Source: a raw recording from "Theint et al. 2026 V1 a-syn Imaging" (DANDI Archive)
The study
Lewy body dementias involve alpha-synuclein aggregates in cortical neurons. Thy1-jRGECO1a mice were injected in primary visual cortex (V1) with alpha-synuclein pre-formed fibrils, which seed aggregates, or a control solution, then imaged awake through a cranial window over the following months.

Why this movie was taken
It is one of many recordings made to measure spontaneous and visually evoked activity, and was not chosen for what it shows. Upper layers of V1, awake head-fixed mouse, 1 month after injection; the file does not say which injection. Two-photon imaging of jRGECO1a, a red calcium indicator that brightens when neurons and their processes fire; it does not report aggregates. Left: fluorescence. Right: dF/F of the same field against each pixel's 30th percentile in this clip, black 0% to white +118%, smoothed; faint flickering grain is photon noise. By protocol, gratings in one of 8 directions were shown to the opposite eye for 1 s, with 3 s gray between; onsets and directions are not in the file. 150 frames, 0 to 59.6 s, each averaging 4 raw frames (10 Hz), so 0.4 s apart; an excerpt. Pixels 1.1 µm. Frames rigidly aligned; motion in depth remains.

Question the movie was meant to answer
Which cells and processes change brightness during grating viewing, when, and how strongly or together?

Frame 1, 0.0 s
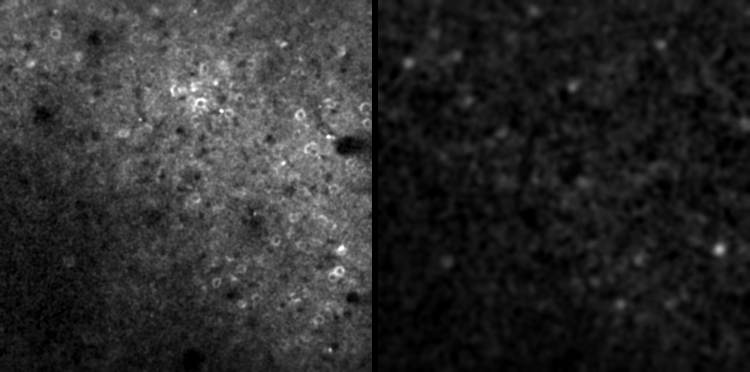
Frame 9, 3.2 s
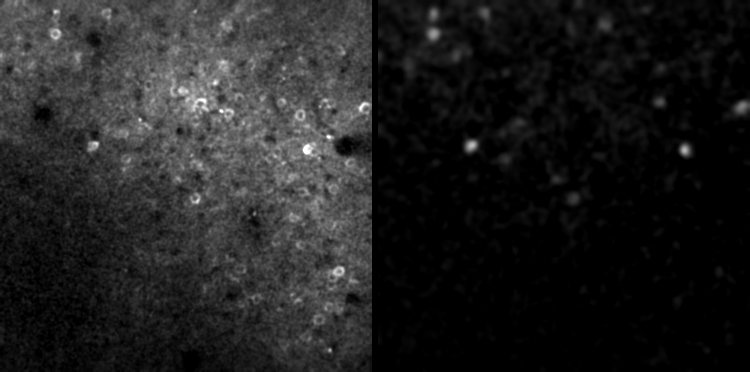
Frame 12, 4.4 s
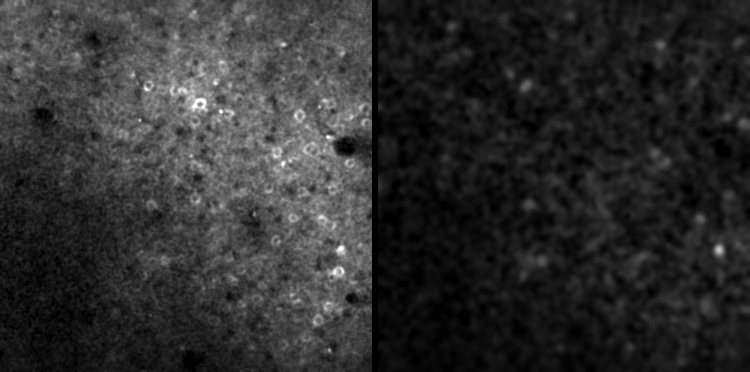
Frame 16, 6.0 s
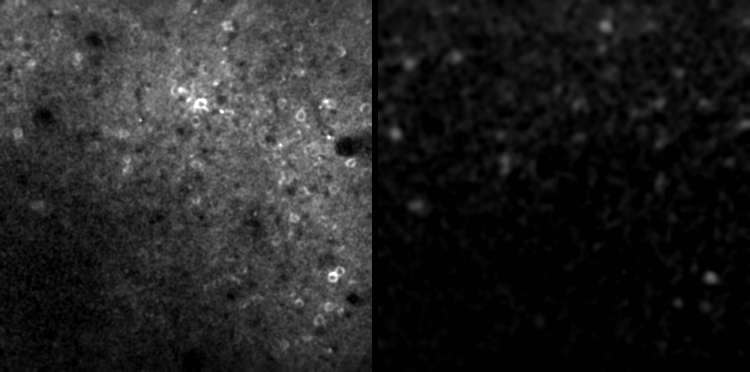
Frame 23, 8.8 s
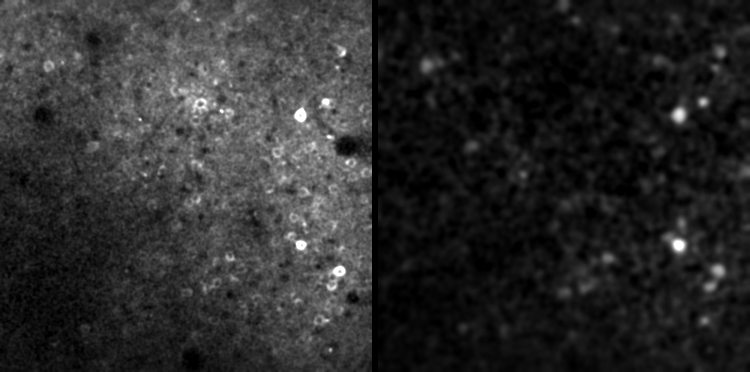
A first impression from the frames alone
One neuron fires just before each of the first four rounds, then loses this timing. Seen: the compact soma is high at 0.0-0.4 s, again at 4.4 s and 8.4 s, and the notes record it at 12.4 s. These are 4.0 s apart and one frame before the round begins, whatever ensemble follows. Later it is raised at other phases (15.2, 18.8, 27.2 and 59.6 s) and, weakly, at 32.0 s. Inference: it may be a short-latency, untuned responder that marks true grating onset and then adapts, or a cell that anticipates a regular stimulus. The loss of locking would need explaining in either case. Four events from one cell could also be coincidence.

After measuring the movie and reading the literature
One early, unreliable neuron during grating viewing
One mouse visual-cortex neuron brightened four times at 4-second spacing, a fraction of a 0.4 s frame ahead of the average of its neighbours, and then fired irregularly; whether the gratings drove it cannot be told from this recording.

The tests that would settle this could not be run: grating onsets, directions, running, pupil and the raw 10 Hz session are not in the file. Two tests that could be run came out against a stimulus-locked cell. Its coupling to the rest of the population is not significant (p=0.32 over the clip, 0.50 early), and phase locking of its 12 events is marginal (p=0.07).

The neuron itself is real. A compact soma brightens by 99, 73, 59 and 68% at 0.4, 4.4, 8.4 and 12.4 s, against noise of about 7%. Movement is at most 0.3 px and a nearby vessel hardly changes. It is the only one of 210 cells that peaks at exactly one phase in all of the first four rounds, and none of 780 cells in five other movies does so. Jittering its events reproduces a run of four with P=0.006, but the cell was chosen by eye.

Does it fire before the round? Only by a fraction of a frame. In rounds two to four it reaches half-height 0.32, 0.22 and 0.10 s before the population mean, yet its clear rises fall in frames where the mean also rises. One frame earlier the cell is slightly up while the mean still falls in two of three rounds, so a weak pre-rise is not excluded. Between 6 and 22% of other cells' events in these rounds are earlier still. Two of 210 cells, this one included, are this early in all three rounds. Averaging four raw frames makes such a lead look like a whole frame.

Does it lose its timing? It peaks at the old phase in one of the next 11 rounds. But an off-beat event falls inside the early period, at 10.4 s, and its later events lean towards late gray (p=0.07). The clip starts about 55 s into the recording, so these were probably not the first gratings, and adaptation from the start of the series is a poor account.

In this mouse's 3-month movie a soma near the expected place prefers one phase (p=0.026), but its identity is unproven.

The nearest work I opened, PMC10849505, already describes upper-layer V1 cells that peak at onset and cells that ramp at the end of gray before any learning. What is left is one cell in one minute. I read it as an early, unreliable visual responder (about 50%), with coincidence close behind (about 33%). The source paper could not be opened and the injection is unknown, so nothing here bears on alpha-synuclein.

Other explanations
(1) Coincidence of a self-paced or spontaneous cell, about 33%. For: picked by eye among 210 cells, non-significant coupling, marginal locking, off-phase events. Against: P=0.006 for this cell and 0.00-0.07 such cells expected against 2 seen; none among 337 cells of the two spontaneous movies.
(2) Anticipation or a late-gray ramp, about 12%. For: half-rise leads the population mean in 3 of 3 rounds measured; small rises (z 1.0 and 2.0) while the mean still falls in 2 of 3; late events at mean phase 8.8 (p=0.07). A soma about 5 px from the registered site at 3 months has VS 0.59, p=0.026, but its identity is unproven and its own population coupling is p=0.08. Against: the clear rises coincide with the population's; 3 of 55 cells with enough late events, this one included, share the late-gray clustering.
(3) Adaptation to the start of the series, below 3%: the clip begins at raw frame 547, about 55 s into the recording, so gratings had probably been running (inference).
(4) Motion, depth or neuropil artefact, below 3%; motion in depth was tested only through one vessel and soma shape.

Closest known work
PMC10849505 (opened), the nearest: L2/3 V1 two-photon imaging in which some cells peak near stimulus onset and a subpopulation ramps up to the end of gray, at baseline and in early trials, so not learned. Same: V1 cells with preferred times at onset or late gray. Different: 250 ms elements with 800 ms gray, population averages, cells not followed through drop-out. Left as new: only that one cell was regular for four rounds and then irregular, which one minute cannot establish as a phenomenon.
PMC9981605 (opened, passages only): V1 responses to gratings modelled trial by trial by adaptation and expectation; no onset-marking cell.
PMC5030095 (abstract only): behavioural state changes V1 pyramidal visual responses; a possible cause, not measured here.
PMC8643497 (abstract only): alpha-synuclein pathology and cortical dysfunction; the abstract shown does not treat response timing.

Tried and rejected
Correction to my first draft: it said the population mean starts to rise at 4.0 s with this cell. It does not; the mean falls at 4.0 s and 12.0 s and rises at 8.0 s.
Motion and vessel control: no artefact. Period correction to 9.92 frames: does not restore locking. Cross-correlation: cell leads by 1 frame, not significant. Stimulus-phase null (0.05 such cells expected) uses pooled phases, so it cannot separate a reliable visual cell from a rhythmic one.
3-month movie: field matched (NCC 0.24), local match 0.30, neighbouring somata do not line up, identity unproven. 2-month movie: not registered (NCC 0.07).
Could processing produce it? The soma's transients, no: they are seen in plain fluorescence at soma shape. The 'one frame before' can partly: averaging 4 raw frames into 0.4 s turns leads of 0.1-0.3 s into an apparent whole frame, and slower neighbours peak later. The excerpt can make the 'first four': 600 of 1500 raw frames, starting at 547, so 'first' means first in the clip.

